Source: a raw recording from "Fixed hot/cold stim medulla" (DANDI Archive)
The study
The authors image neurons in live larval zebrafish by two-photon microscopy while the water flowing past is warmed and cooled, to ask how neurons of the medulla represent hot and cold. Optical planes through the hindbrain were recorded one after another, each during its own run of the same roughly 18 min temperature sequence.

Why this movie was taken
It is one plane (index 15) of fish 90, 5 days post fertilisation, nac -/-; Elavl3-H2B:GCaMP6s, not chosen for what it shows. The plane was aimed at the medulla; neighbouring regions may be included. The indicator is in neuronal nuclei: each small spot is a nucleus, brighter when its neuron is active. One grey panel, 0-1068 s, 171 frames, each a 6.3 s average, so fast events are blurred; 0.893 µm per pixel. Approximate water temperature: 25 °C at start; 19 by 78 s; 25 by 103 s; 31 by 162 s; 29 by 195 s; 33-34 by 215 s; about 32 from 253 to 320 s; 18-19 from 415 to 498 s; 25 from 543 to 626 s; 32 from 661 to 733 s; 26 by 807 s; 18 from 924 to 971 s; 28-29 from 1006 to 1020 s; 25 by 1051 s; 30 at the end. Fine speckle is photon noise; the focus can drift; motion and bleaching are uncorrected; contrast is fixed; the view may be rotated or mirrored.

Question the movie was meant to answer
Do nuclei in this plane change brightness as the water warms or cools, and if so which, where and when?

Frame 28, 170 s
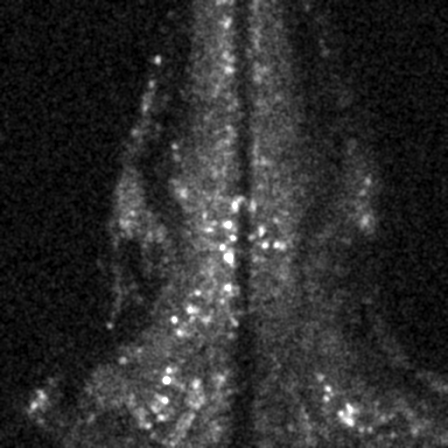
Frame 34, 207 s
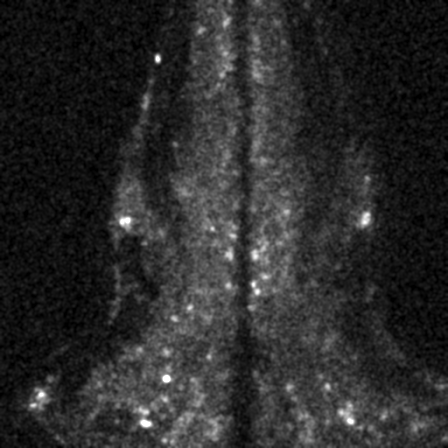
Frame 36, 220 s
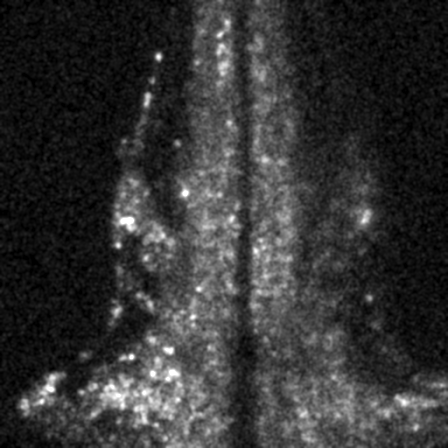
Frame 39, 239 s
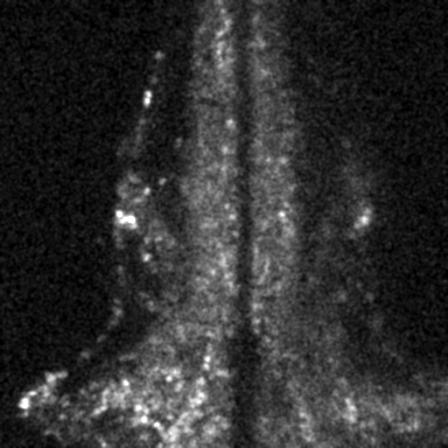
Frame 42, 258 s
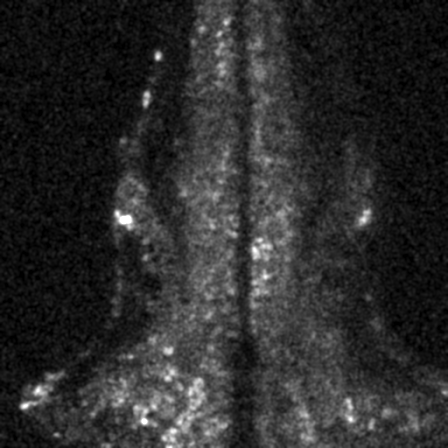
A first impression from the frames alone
One-sided oblique group follows warming beyond about 25 °C, and not the rewarming that stops at 25 °C. Seen: the group is clear at 170 s (after 31 °C), 660-666 s (heating to 32 °C) and 1037 s (after 28-29 °C), each time transiently. It is not seen at 578-609 s, when rewarming stopped at 25 °C although paramedian and flared-region cells were strongly active. It is faint at 214 s and at 1068 s. No mirror group is seen. Inference: this suggests a threshold or high-warmth channel with adaptation, separate from the rewarming population. The 1037 s peak lags the water peak, so it is delayed or is a downstream motor or turn state. The group does not look identical each time, so set membership needs checking.

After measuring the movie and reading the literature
Hindbrain cells ignore rewarming but signal further warmth
In one larval zebrafish, five neighbouring hindbrain cells, like many others on both sides of the same image plane, stayed silent when cold water was warmed back to 25 °C but fired briefly in most warmings that went beyond about 28 °C; whether they sense warmth or follow the fish's movements is untested.

What cannot be settled comes first: there is no tail record and no graded temperature series, so whether these cells sense warmth, and whether they have a threshold or adapt, is untested.

What is seen: an oblique patch on one side of the hindbrain holds seven nuclei that respond to the first warming. Five of seven behave as the first reader said. In the four full warmings beyond about 28 °C they respond in 5, 5, 5 and 4 of 5 cells (some weakly), and in the last frames in 4 of 5. None of the five crosses 5 SD on the 25 °C plateau or at the earlier rewarming to 25 °C. The same holds without registration. Seventy spots elsewhere are bright on the plateau, and image shift and texture there match the response epochs, so lost signal or focus does not explain the silence.

One control sharpens this. From 78 to 103 s water warms 6.2 °C at about 0.25 °C/s, like the first effective warming, but ends at 25 °C; 0 of 5 respond. The group also stays quiet as water cools through 32 to 28 °C at 326-345 s. So in this run neither step, rate nor level alone suffices; warming into a high level fits best.

Much counts against a special one-sided channel. Two nuclei in the patch do respond to the rewarming. Across the plane 41 of 86 responders share the profile, and the patch is not enriched (5 of 7 against 36 of 79, p = 0.25). The profile is equally common left and right (27 of 55, 14 of 31, p = 0.82). The missing mirror patch is therefore more likely plane tilt than lateralisation, although z16 is borderline left-biased. C has events during cooling, once near 19 °C, and F once near 30 °C. The group falls away near 34 °C. In the last episode the cells stayed silent at 28.0 to 28.6 °C for 13 s before starting at 1023 s, so no fixed water threshold fits; most other nuclei tested started equally late.

The adjacent plane, recorded in its own run, is the independent check. Four of 5 patch responders there are silent at both rewarmings and respond in the fourth warming, against 7 of 82 elsewhere (p = 0.0007). But only 1 of 5 responds in the third warming to 32 °C. The patch was not found in two other planes or two other fish, at unmatched depths.

A phasic, level-gated warmth response is favoured (about 55%) over a heat-driven motor or turn state (about 35%), which would explain the bursts and skipped episodes. Averaging over 6.3 s could hide separate swim bouts. The record has no results. The nearest opened paper finds level-dependent warm coding in mouse cortex; what is left as new is the place and the phasic form, in one fish.

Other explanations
1. Heat-evoked motor, struggle or turn state, about 35%. For: onset in one frame at 1023 s, bursts on the hot plateau, first-episode peaks differing by about 13 s between z15 and z16, missing third response in 4 of 5 z16 cells, occasional events during cooling. Against: the first and fourth warmings recruit the patch in both runs. Needed test: tail tracking; cannot be run.
2. Plane depth or drift, about 5% for the whole pattern. Against: matched shift and texture at the silent plateau and the last response; A and C return at 263-301 s despite a larger shift. It could explain missing members (D at 1036 s, B at 660 s) and part of the z15/z16 difference; z motion itself cannot be measured from one plane.
3. Pure rate or step-size detector, under 5%: 0 of 5 at 78-103 s, one comparison only; skin temperature was not measured.
4. Real lateralisation. The mirror position is nearly flat, but the response type is not lateralised in z15 (27 of 55 left, 14 of 31 right, p = 0.82); z16 is borderline (18 of 63 left, 2 of 24 right, p = 0.05; outside the patch 14 of 58 against 2 of 24), while z8 is even (14/15). Left and right seem cut at different depths, so plane tilt is the likelier reason for a missing mirror patch, about 75%; matched-depth mirror planes were not available.

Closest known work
Nearest opened: PMC9946826 (passages by keyword), mouse cortex: warming coded by absolute temperature, cooling by size of change. Same: warm responses depend on the level reached. Differs: species, region, slow flow stimulus. Left as new: only the place (larval zebrafish hindbrain) and the phasic form.
PMC10171858 (opened by keyword): zebrafish hindbrain turning circuit at 18-33 °C; temperature changes left/right persistence. Same: hindbrain, temperature range. Differs: held temperatures, no warming-gated cells in the passages read.
PMC8456632 (opened by keyword): bath temperature raises turn fraction and angle; behaviour only; supports the motor rival.
PMC5985529 (Haesemeyer 2018, heat-evoked swimming in larval zebrafish): not in the open collection, known from reference lists. From memory it has transient and sustained hindbrain heat cells; a lead, not a test.
PMC10849091 (Palieri 2024): not opened, reference list only.
PMC4978520: searched for temperature and heat, no match.

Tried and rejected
Drift as cause of the silent plateau (rejected by shift and texture match; same result unregistered). Loss of signal on the plateau (70 bright spots elsewhere). Step-size or rate coding (78-103 s control, one pair). Fixed 28 °C water threshold (13-19 s silence at 28-28.6 °C). Patch as a special population in z15 (5 of 7 against 36 of 79, p = 0.25). Lateralised response type in z15 (p = 0.82); my earlier side counts (10/1 in a check) used all warm-active spots with other criteria and lacked a per-side denominator, so I do not rely on them. Registration jitter as a movement proxy: no clear link with onset, weak evidence after averaging.
Data handling: each frame averages 15 raw frames (6.3 s), smoothed 1.3 px. This blurs bursts, could make separate bouts look like one synchronous onset, and can merge close nuclei; it cannot create silence on the plateau with responses elsewhere. There is no projection, and the whole run was used, not an excerpt. The five nuclei were picked because they fit, so their z15 counts are descriptive; the z16 patch count is the independent check.

